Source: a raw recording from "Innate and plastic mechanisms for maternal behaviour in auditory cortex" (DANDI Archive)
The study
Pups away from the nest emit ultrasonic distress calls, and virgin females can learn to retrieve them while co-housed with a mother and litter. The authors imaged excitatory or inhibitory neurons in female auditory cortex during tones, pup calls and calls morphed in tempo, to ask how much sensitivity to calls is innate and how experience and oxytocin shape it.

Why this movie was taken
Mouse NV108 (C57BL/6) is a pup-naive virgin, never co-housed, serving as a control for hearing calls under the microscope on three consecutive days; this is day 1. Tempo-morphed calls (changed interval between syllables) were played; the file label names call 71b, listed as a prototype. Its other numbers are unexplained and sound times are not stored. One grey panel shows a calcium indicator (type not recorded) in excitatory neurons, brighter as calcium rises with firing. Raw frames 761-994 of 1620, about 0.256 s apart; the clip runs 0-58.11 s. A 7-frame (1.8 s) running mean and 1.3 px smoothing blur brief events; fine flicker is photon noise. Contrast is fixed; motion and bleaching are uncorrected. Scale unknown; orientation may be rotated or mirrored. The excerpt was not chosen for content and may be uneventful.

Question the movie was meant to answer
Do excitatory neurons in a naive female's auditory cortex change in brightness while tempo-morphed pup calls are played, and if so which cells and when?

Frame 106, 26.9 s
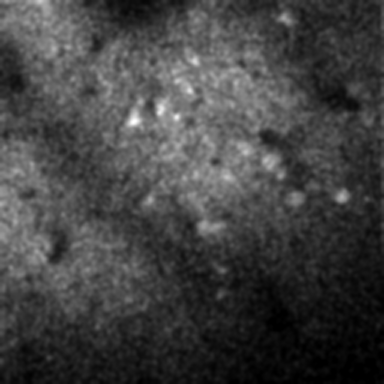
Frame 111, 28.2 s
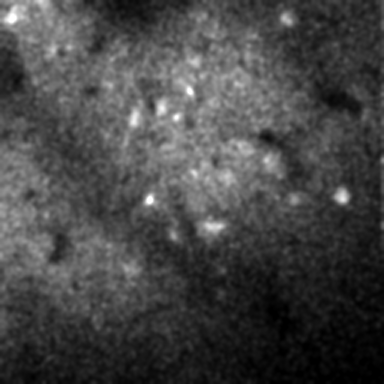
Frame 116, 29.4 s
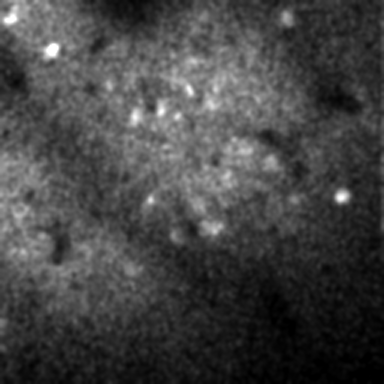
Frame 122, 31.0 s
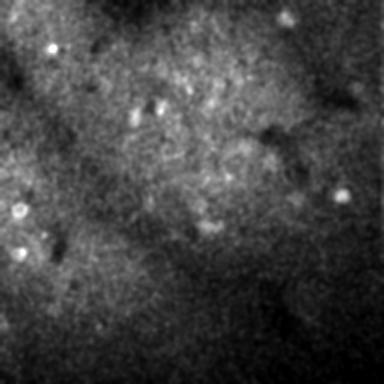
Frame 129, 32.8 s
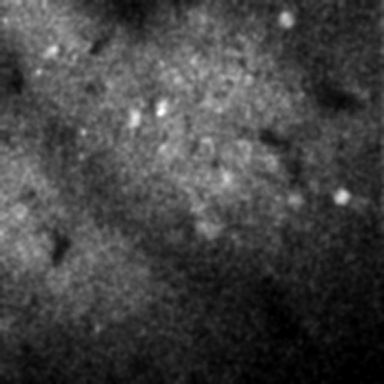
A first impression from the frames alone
Part of the 26-31 s group appears to re-form at 41-42 s at the same sites. Seen: at 28.2-29.7 s a short streak, a small spot beside the central pair and a soft body in the patch stand out. At 41.5-42.0 s faint signals return at what look like the same three places, while the ring-like cell and its neighbour repeat their paired rise. The streak site shows again near 51.5-52 s. The notes treat 41 s as a new burst with miscellaneous patch spots. Other members of the first group (patch-margin spot, extreme-corner body) do not return, and the patch neuron joins only the second time. Inference: this may be a partly recurring ensemble, or processes of one neuron plus shared drive. In other cortical work, spontaneous and evoked events often reuse overlapping ensembles. A repeated focus shift could also bring back the same sites.

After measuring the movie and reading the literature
Two flickering spots are probably one nerve cell
Two spots in a mouse's hearing cortex brightened together in all eight events counted across two recordings, as two pieces of one nerve cell would, while the larger group they seemed to belong to came back only in part.

Untested first: no z-stack to trace the process, no sound times, and only smoothed excerpts of the raw recording. What joins the spots, and what drives them, is therefore inferred.

The reader suspected that part of a group active at 26-31 s re-formed at 41-42 s. Sites do return. After registration (drift below 0.7 px) the streak and the small spot reappear within about 2 px, and the ring cell and its neighbour rise again. The soft body is not clear of noise. Counting streak and spot as one unit, 3 of 9 first-burst units are up near 41 s, which shifted traces match somewhere in nearly every run. Choosing only returning units gives p of about 0.02, but that selection uses the answer. The first episode is itself staggered over about 3 s.

The firm result is narrower. Streak and spot brighten together in 5 of 5 events here and 3 of 3 in a second recording of the same field. With both episodes removed they remain the most correlated of 1,942 pairs of active sites (0.84; next 0.66). The running mean does not produce this: frames too far apart to share it give 0.86-0.92. Motion and brightness proxies do not remove it, and a fixed-offset ghost is unlikely. I infer two pieces of one neuron, about 80%.

Against this, nothing visible joins them and the midpoint does not follow. In the second recording the correlation is lower (about 0.7) and drops to 0.50 without the two largest events. High correlation can also arise between distant sites: two 277 px apart reach 0.80 in this clip, though 0.02 in the second. Streak shares some signal with other sites and with global brightness.

Nor are the other sites wholly independent. In the second recording 10 of 36 pairs exceed their own 95% shift level, and mean correlation (0.12) is above chance; but which pairs are correlated does not carry over (r=-0.12). Weak shared drive with changing members fits better than one fixed group. Its source is untested: sound, arousal, or residual haze or motion.

The nearest known result is that tuft branches of one neuron in visual cortex correlate at 0.92 (PMC6974354); methods work warns that unlinked pieces of one cell are overcounted (PMC12121936). Nothing new in principle remains. The source paper could not be opened. The finding is ordinary: probably one neuron counted twice, overlapping a few others. A z-stack and the raw recording aligned to sounds would settle it.

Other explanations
(1) Partly recurring ensemble, about 15%. Against: all nine first-burst units give 3 of 9 near 41 s, which shifted traces reach somewhere in 99.4% of runs (p=0.077 at that fixed time). Pair pattern does not carry over to the second recording (r=-0.12, p=0.76); ring-neighbour r there is 0.02. For: selected units coincide at 41 s (process, ring, neighbour, soft p=0.0185; without soft p=0.021), but they were selected because they returned.
(2) Weak shared drive, including a common sound response. For: in the second recording mean r over 36 pairs of first-burst sites is 0.12, above all 2,000 shifts. So these sites are not independent. The source (sound, arousal, residual haze or motion) is untested. About 50% as a contributor to the overlap; not exclusive of one neuron.
(3) Repeated focus shift, below 5%. Against: sharpness barely follows streak or spot (-0.06, -0.14), regression leaves r=0.79, and five first-burst units do not return. For: weak correlations with motion components, up to 0.36 main and 0.52 second. Axial motion was judged from proxies, not measured.
(4) Fixed-offset ghost image, below 3%. No other tested site correlates above 0.39 with the point at that offset, versus 0.90.
(5) Photon noise. Unlikely for streak, spot and neighbour; not excluded for the soft body at 41 s.

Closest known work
Nearest: PMC6974354 (opened, passages). Sibling apical tuft branches of single layer 5 neurons in mouse V1 correlate at 0.92. Same: separate in-plane pieces with near-identical signals. Differs: reconstructed neurons in visual cortex; here identity is inferred, and our second-movie value (about 0.7) is lower.
PMC12121936 (opened, passages): disconnected ROIs of one axon or dendrite are overcounted unless grouped by correlation (0.8 used). Same problem; CA1 axons.
PMC8376248 (opened, passages): recurring cortical ensembles above shuffle in visual cortex. Ours does not pass an unselected shuffle.
PMC6968873 (opened, passages): correlated spontaneous activity in auditory cortex, with a stable core and variable periphery over weeks. Fits weak shared coupling.
PMC12685297 (opened, passages): repeats of one sound activate differing ensembles in auditory cortex.
Left as new: nothing in principle; only this example.
PMC7677212: not openable.

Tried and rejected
First-burst pattern versus every frame: the peak near 40 s (0.38) is no better than near 36 s (0.4) or 18 s (0.35). Fixed-offset ghost and focus shift by proxies rejected. Running mean as the cause of the streak-spot correlation rejected: frames spaced by the averaging window keep it. High correlation alone as proof of one neuron rejected: corner and m3 reach 0.80 in one clip. Day 3 alignment failed. A second pair, (255,185)-(280,217), keeps r=0.85 and 0.78 in the two movies (0.57 and 0.80 after exclusions) and may also be one cell.

